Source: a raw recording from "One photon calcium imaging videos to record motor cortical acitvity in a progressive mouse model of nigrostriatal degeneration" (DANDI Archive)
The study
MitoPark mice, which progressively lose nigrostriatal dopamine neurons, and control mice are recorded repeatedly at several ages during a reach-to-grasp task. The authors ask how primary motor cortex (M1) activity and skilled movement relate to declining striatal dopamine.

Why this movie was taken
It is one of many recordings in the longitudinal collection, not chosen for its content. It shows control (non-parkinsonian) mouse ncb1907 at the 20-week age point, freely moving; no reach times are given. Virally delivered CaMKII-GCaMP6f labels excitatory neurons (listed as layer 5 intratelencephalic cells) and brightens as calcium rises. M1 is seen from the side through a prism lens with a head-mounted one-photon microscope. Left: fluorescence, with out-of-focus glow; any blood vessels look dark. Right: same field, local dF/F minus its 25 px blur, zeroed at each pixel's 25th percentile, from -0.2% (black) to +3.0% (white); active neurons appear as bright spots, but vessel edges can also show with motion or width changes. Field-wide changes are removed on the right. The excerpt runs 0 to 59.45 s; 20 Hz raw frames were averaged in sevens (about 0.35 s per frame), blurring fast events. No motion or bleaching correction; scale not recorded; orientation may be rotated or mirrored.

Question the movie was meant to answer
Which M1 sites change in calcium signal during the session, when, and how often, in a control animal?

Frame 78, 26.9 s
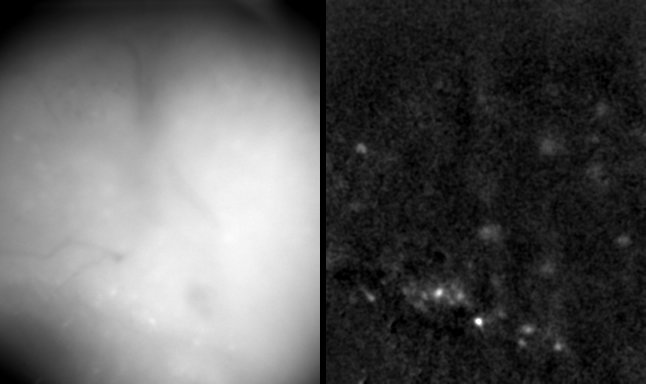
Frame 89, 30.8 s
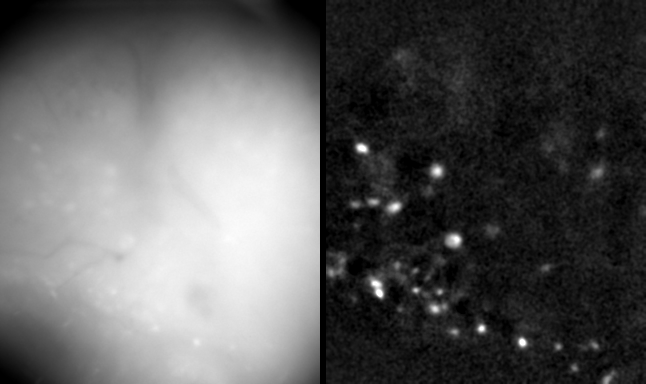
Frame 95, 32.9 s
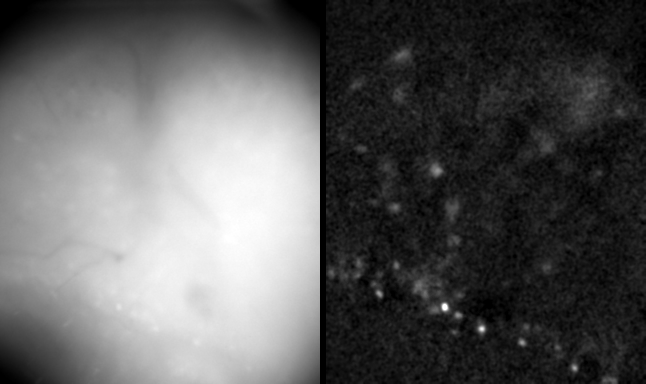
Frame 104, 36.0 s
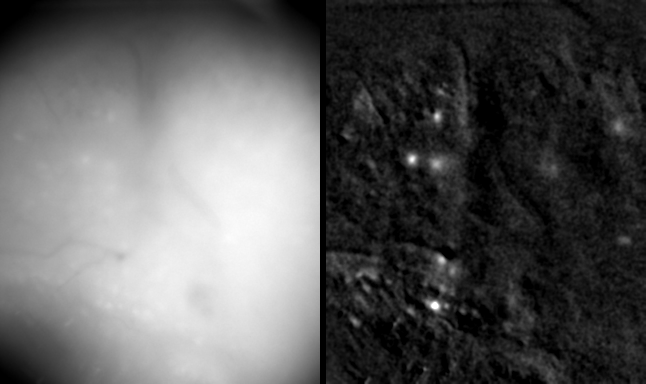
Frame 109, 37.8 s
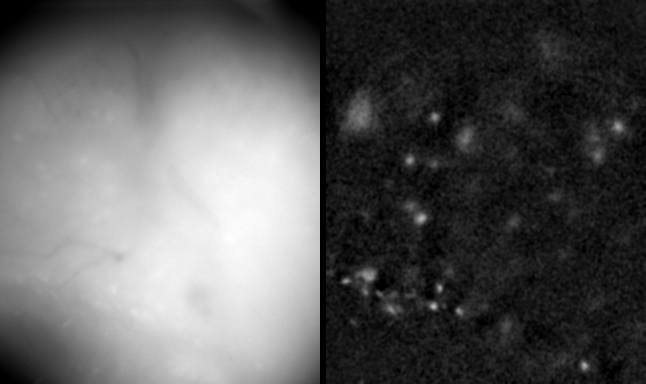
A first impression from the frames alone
A recurring chain of far-end band cells dominates only after the 25 s tissue shift, while an earlier far-end cell drops out. In the sampled frames, one far-end band cell is the clear repeat site early on (3.1-3.5, 15.0-18.5 s). It is not clearly seen again at that exact spot. From 26.9 s a different row of compact spots recurs at fixed positions: in part at 26.9-28.7 and 42.0-42.3 s, more fully at 30.4-32.9 s, and together at 46.9-49.3 s. The row takes part in both wide recruitments and also lights up in part between them, so it behaves like a reusable ensemble with flexible membership. At least one site near the start of the row was already active at 0.0 s, so the switch is not absolute. A change of network state is one inference. A lasting small focus change after the 24.8-25.5 s shift is a serious alternative, although the lateral vessel edges vanish by 25.9 s.

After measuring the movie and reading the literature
A cell row fires together; switch unproven
In one minute from one mouse, a short row of four or five neighbouring bright spots, probably nerve cells, tends to light up together, but three of the five were already active before the tissue moved, so a switch to this row at that moment is not shown.

What counts against the finding comes first. Three of the five sites in the row (A1, C, D) are already active before the 25 s tissue shift, C and D together at 5-7 s, and the cell said to drop out, E, returns at 39.5 and 53-54 s, though more weakly. The sampled stills missed or underplayed these events. Only two of five sites, A2 and B, lack a clear event before 26 s.

The rest is seen. Five compact spots at fixed positions recur after 25 s, at 27-34 s, in part at 41-44 s, and all together from about 46 s. They are also visible in the raw fluorescence. The row is more active later, and E earlier.

Does this mark a change at 25 s? Across the field, 31 of 96 sites fire on one side only, against 32.4 expected, and no other tested split stands out. None of six movies shows excess turnover at this cut. This test finds an implanted switch in half the sites 97% of the time, but in a tenth of them only 15%. A field-wide switch is unlikely; one limited to these cells is not excluded. For the named sites the imbalance looks strong if cells are rotated independently (p = 0.0025, chosen after seeing them), but ordinary when their co-firing is kept (19% of rotations).

A lasting focus change is a poor explanation. The field returns, and vessel sharpness stays at levels that a one-pixel blur would have visibly lowered. One spot, C, does narrow by about 8%, but others do not.

The co-activity is better supported than the switch. The four-site trace correlation, 0.64, exceeds the best neighbouring foursome in all 120 shuffles, and some remains without the two wide episodes (0.28, p = 0.009 uncorrected). Yet removing the population mean gives p = 0.075, onset timing fails in the whole field and the band, another overlapping foursome scores higher, and none of five other movies passes. A seconds-long shared rise is shown in one movie; a dedicated local ensemble is an inference, and shared movement could cause it.

The nearest paper opened, PMC9620742, found no spatiotemporal clustering in layer 5B motor cortex. Ensembles with changing members are known in visual cortex (PMC8376248). The source preprint gives pairwise synchrony only, in the passages read. What is left as new is one unreplicated row, from about 5% of one session. The full session with reach times would decide both questions.

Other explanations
1. Lasting focus or position change at 25 s, about 0.03. Positive control: 1 px blur lowers vessel sharpness from 1.506 to 1.39 and widens spots by 0.16-0.27 px; measured sharpness is 1.51-1.54 before and 1.50-1.53 after, and 3 px blur would still leave about 46-48% of the A2 and B peaks, whereas before 25 s they reach at most 21% and 14%. Against this exclusion: C narrows by 0.21-0.27 px, the size of a 1 px blur; D, A1 and the vessels do not agree.
2. Local change of activity or network state near 25 s, linked to movement, about 0.25. For: A2 and B silent before, named-site p = 0.0025, 29 sites recruited near 30 s against a shuffled maximum 95th percentile of 27. Against: C-D pairing before and after, E returns, block rotation 19%. Cause untested: no behaviour or reach times.
3. Real local group, about 0.35; compatible with the best explanation. For and against as above. Also against: the best foursome in the field is not this row (0.696 against 0.640, sharing A2 and B), near pairs with onset r > 0.5 are 1 against 3.4 expected, and mean pair correlation does not fall with distance.
4. Shared out-of-focus light, about 0.05: separate compact spots, ring background subtracted; could link the touching A1 and A2.
5. One branched neuron, about 0.03: A1 alone at 10.5 s, C and D without A2 at 5 and 42 s.

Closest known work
PMC9620742 (opened, passages): nearest. Two-photon imaging of layer 5B IT and PT neurons in mouse forelimb motor cortex during a push/pull task; neighbouring cells did not show correlated activity or spatiotemporal clustering. Same: no general distance effect in my movie. Differs: one locally co-active row in one-photon data, behaviour unknown.
PMC8376248 (opened, passages): recurring co-active ensembles, stable or transient, with neurons lost and gained, tested by shuffling, in mouse visual cortex layer 2/3. Same kind of group; differs in area, layer and time scale (days to weeks).
PMC13252005 (opened, passages): source preprint; pairwise IT synchrony as distributions, no local groups.
PMC13483955 (opened, 1,733 characters, no match): not relevant.
Left as new: at most one unreplicated row in one minute of one mouse.

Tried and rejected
Lasting focus change: rejected using a blur control, with C's narrowing as a dissenting measurement. Display artefact: the left panel shows the same events; the right panel clips peaks. Repeated frames: none, smallest mean difference 4.2 levels. Not used: the random-group quantiles in a check (NaN), and population-regressed pre-25 s correlations in a check (up to 0.92 between silent traces, an artefact of regression); the same weakness makes the whole-clip regressed value a rough guide only. Earlier one-sidedness index: 0.45 of sites against 0.50 expected. Could not be run: demixing, 20 Hz data, full session, behaviour video.
Processing: seven-frame averaging (0.35 s) blurs onset order. Blur subtraction and percentile zeroing do not create the events, since they are in the left panel. Excerpting can create the apparent switch: 1,197 of 24,673 raw frames, about 5%, were seen.

